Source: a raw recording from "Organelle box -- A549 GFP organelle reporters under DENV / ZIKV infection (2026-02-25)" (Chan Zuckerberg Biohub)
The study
Live human A549 lung adenocarcinoma cells, each well carrying one GFP-tagged organelle marker, were imaged in 3D every 6 h on a spinning-disk confocal in two uninfected wells, a Dengue-virus well and a Zika-virus well. The collection pairs organelle reporters with label-free phase across these conditions.

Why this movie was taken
It is one uninfected control field from well A3, one of 17 control fields with this marker (wells A3 and B3); it was not chosen for what it shows. Left, in grey: GFP-tagged NCLN, a marker for endoplasmic reticulum, as a maximum projection that may not span the cells' whole depth, shown with gamma 0.7 and fixed contrast; the brightest parts can saturate. Right: one plane of label-free phase reconstructed from brightfield. No nuclear or membrane channel is shown. Scale 0.352 µm per pixel. Only 4 frames, at 0, 6, 12 and 18 h after the first; cells can move, divide or detach unseen between them. No correction for bleaching, drift or focus was added. Fields of one well may overlap and are not independent replicates.

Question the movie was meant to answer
Without virus, how do the NCLN-GFP signal and the cells' shape, number and arrangement compare between time points over 18 h, as a baseline for infected wells?

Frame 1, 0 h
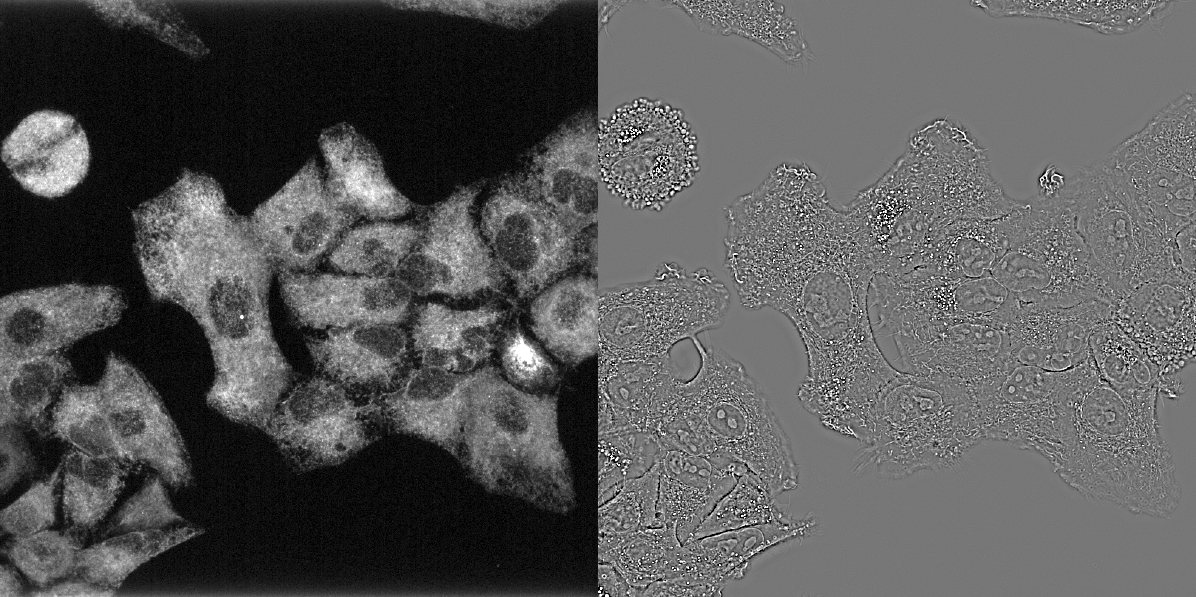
These are A549 lung adenocarcinoma cells growing as adherent, epithelial-like islands with room to spread. Their tagged protein, NCLN (nicalin), is an ER membrane protein; in other work it partners with NOMO and TMEM147 at the Sec61 translocon, helping multipass membrane proteins insert (PMC7505659). Dengue and Zika remodel ER membrane into replication sites, so this uninfected field asks how much the ER and the cells change through growth, migration and division alone.

At the start the cells look well spread and proliferative. Two islands are separated by bare substrate, and the phase image shows intact nuclei with nucleoli. NCLN-GFP fills the cytoplasm and is weaker over nuclei, as expected for ER; the remaining signal there probably comes from ER above or below. In the large cell at the island's edge, the ER thins into a coarse mesh toward a broad margin, where flattened cytoplasm probably makes the network resolvable.

One isolated, bleb-covered rounded body, about 30 µm wide, is crossed edge to edge by an uneven NCLN-poor band. Phase shows a bounded, nucleus-like outline lying along the band and a cluster of granules on each side, so this is more likely two unspread cells pressed together, perhaps new sisters, than one cell in metaphase; a binucleate cell is also possible. Its brightness may reflect thickness rather than more NCLN. A small, bright, compact cell in the larger island could be dividing, newly divided or dying.

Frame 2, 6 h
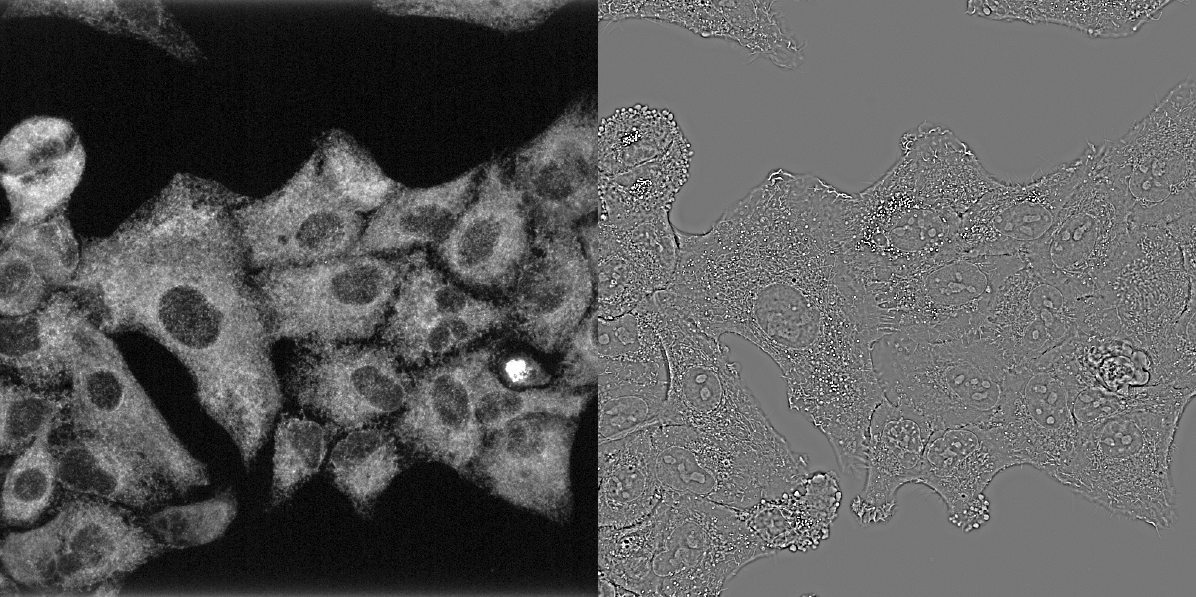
The uninfected cells are closing the gap between islands by spreading and migrating. The large edge cell's nucleus has shifted about 14 µm toward its neighbours, and the cell now meets them, leaving a slit of bare substrate. Its NCLN-GFP still fills the cytoplasm around a clear nucleus, so the ER has probably been carried along with the changing cell shape.

At the lower edge of the larger island, two small cells now sit side by side with ruffled or blebbing tips, where one larger cell lay before. They are probably sisters from an unseen division, now respreading.

The small bright cell has become a saturated, shrunken mass, crumpled in phase, which favours death, probably with its ER condensed or collapsed. Control cells therefore also produce very bright ER.

The isolated rounded body, if it is the same one, is still round and blebbed and now touches neighbours. Phase resolves a boundary across it, with a pale nucleus and a granule cluster on each side, matching two NCLN-poor patches. It is therefore best read as two cells in interphase that have not yet spread; they may be sisters, but their division was not seen, and nothing here indicates a mitotic arrest.

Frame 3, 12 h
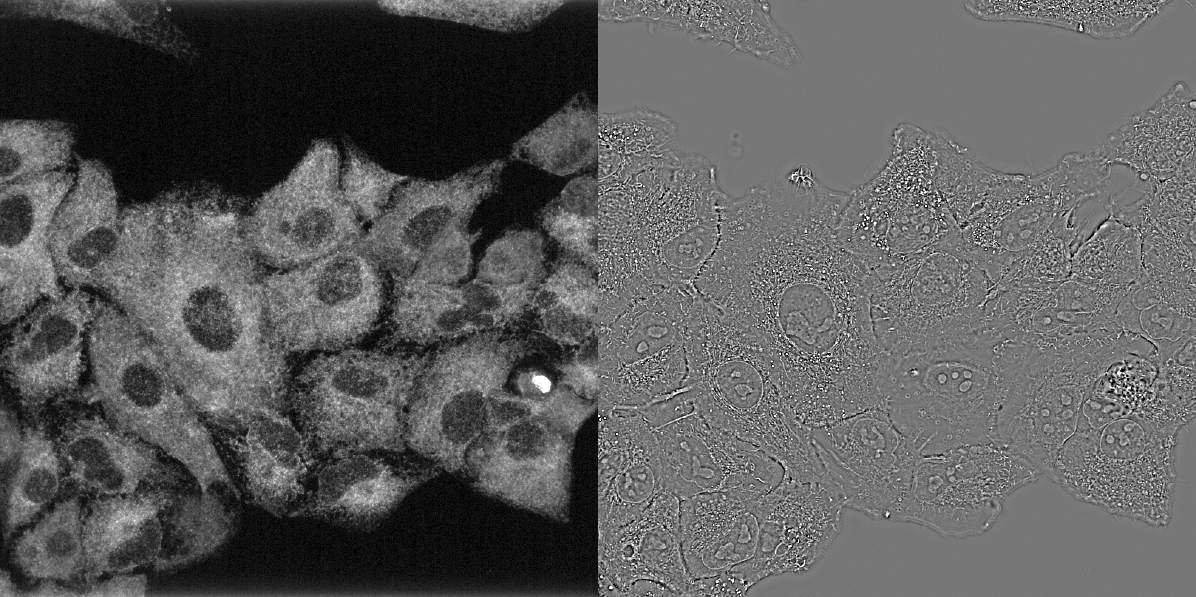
The uninfected cells have closed the slit between the islands. The neighbour on its far side did most of the moving: its nucleus advanced about 14 µm, against roughly 7 µm for the large cell. That cell has lost its pointed tail and extends a thin front where the ER again opens into mesh, probably as the cytoplasm flattens.

The contacts are not permanent, because a gap has opened on the island's other side. Two compact cells with no clear NCLN-poor nucleus now flank its inner end, about where a single interphase cell stood at 6 h, and strands across the gap in phase look like retraction fibres. That cell probably rounded up and divided, pulling away from its neighbours, though simple retraction remains possible.

The bright rounded pair is gone, and flat interphase-like cells occupy its place, so the pair most likely respread, though detachment is not excluded. The presumed sisters at the lower edge have also flattened and lost their blebs, supporting post-mitotic respreading.

The dying cell's ER remnant persists in an NCLN-poor pocket, possibly engulfed by a neighbour. Elsewhere NCLN-GFP stays cytoplasmic with similar brightness: shape changes here without obvious ER reorganisation.

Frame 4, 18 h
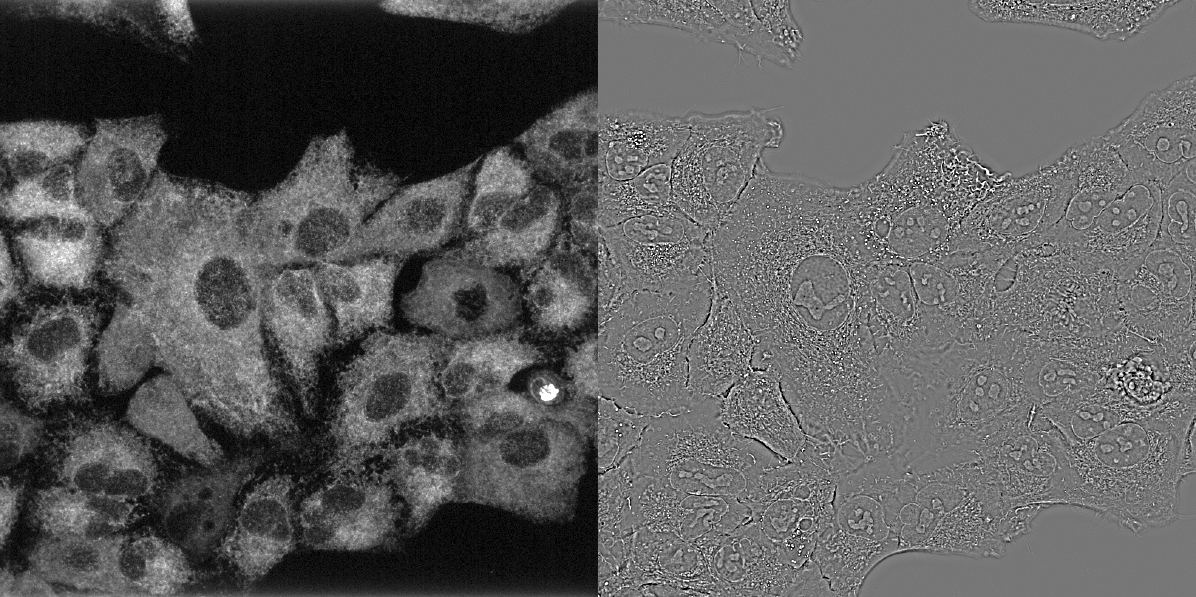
The uninfected island keeps proliferating while its cells spread. One cell has probably entered mitosis: its NCLN-poor centre is now a ragged patch, where phase shows short rod-like texture instead of a bounded nucleus. Prometaphase fits, with ER kept off condensed chromosomes; in other human cells the spindle region is likewise largely free of ER (PMC9066052). The cell has not fully rounded up.

Paired, smaller cells now lie beside the large cell and at the island's far left, probably sisters from divisions between frames. Two compact cells with obscured nuclei occupy the former place of an elongated neighbour and may be another pair, resembling the compact two beside the gap at 12 h. One cell near the lower edge has several small NCLN-poor compartments, which could be a lobed nucleus, micronuclei or vacuoles.

The 12 h gap has closed, and two cells with closely apposed nuclei now lie there, perhaps that earlier pair after respreading. The lower edge has advanced over bare substrate. The large cell stays in interphase, its nucleus shifting about 11 µm. Where NCLN is sparse between cells, phase often shows continuous cytoplasm, probably thin, ER-poor margins. The dead cell's remnant persists. Baseline NCLN therefore varies with division, thickness and death, without obvious field-wide ER reorganisation.

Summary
A549 cells grow as adherent islands that spread by migration and division, and their ER is reshaped along with them. NCLN-GFP fills the cytoplasm around darker nuclei throughout, opening into coarse mesh at some flattened margins. At 0 h two islands were separated by bare substrate, and an isolated rounded body had an NCLN-poor band that is best read as the boundary and nuclei of two unspread cells, since by 6 h phase showed a nucleus on each side of a dividing line. By 6 h the large edge cell had met its neighbours, and two small blebbing cells, probably sisters, stood at the lower edge. A small bright cell had shrunk into a saturated mass, probably dead. By 12 h the slit between islands had closed and flat cells replaced the rounded pair, while a gap had opened elsewhere beside two compact cells, probably after a division. By 18 h that gap had closed too, several smaller paired cells suggested further divisions, and one cell was probably in prometaphase. Divisions were inferred from before-and-after states, because none was seen through.

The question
Partly answered. Comparing 0 and 18 h, NCLN-GFP keeps its cytoplasmic, nucleus-sparing pattern, with no obvious field-wide ER reorganisation. Median brightness over the cells falls by about 15% as the NCLN-bearing area grows from about 50% to 67% of the field; spreading into thinner cytoplasm and bleaching could both contribute. Three other uninfected fields show the same direction, with median brightness 10–18% lower and area rising from 46–48% to 65–70%. Strong departures are local: the rounded pair at 0 and 6 h, the dead remnant at 6–18 h, and bright compact cells at 18 h. Cell number rises, by eye from roughly 30 to the upper thirties including partial cells, but cells also cross the field edges. The islands merge across 6–12 h. Six-hour gaps prevent secure lineages or division rates, and a maximum projection cannot separate NCLN amount from thickness. A few control fields, which may overlap within a well, cannot define the baseline's variability.

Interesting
1. The large cell's nucleus measures roughly 16 by 21 µm at 0 h and 19 by 25 µm at 18 h, well above most neighbours, and the cell remains undivided in every frame. It could be polyploid or senescent-like, or simply growing and flattening through one cycle; confidence is low, since 18 h may be shorter than one cycle. DNA-content staining, EdU and longer imaging would test this.

2. A cell with several NCLN-poor compartments at 0–12 h lies where the prometaphase-like cell appears at 18 h. If they are the same cell, a multilobed or multinucleate cell may be entering mitosis; alternatively, the ragged patch is still a lobed nucleus. Confidence is low. A histone reporter imaged every few minutes would decide.

3. The dead cell's bright remnant stays in a rounded NCLN-poor pocket for at least 12 h, while its saturated core shrinks from about 31 to 20 µm². This could mean engulfment by an epithelial neighbour with slow degradation, though bleaching or compaction could also shrink the core. Persistence is clear, engulfment only plausible. Membrane and lysosome markers in 3D, with a pH-sensitive dye, would distinguish an acidified phagosome from debris wedged between cells.

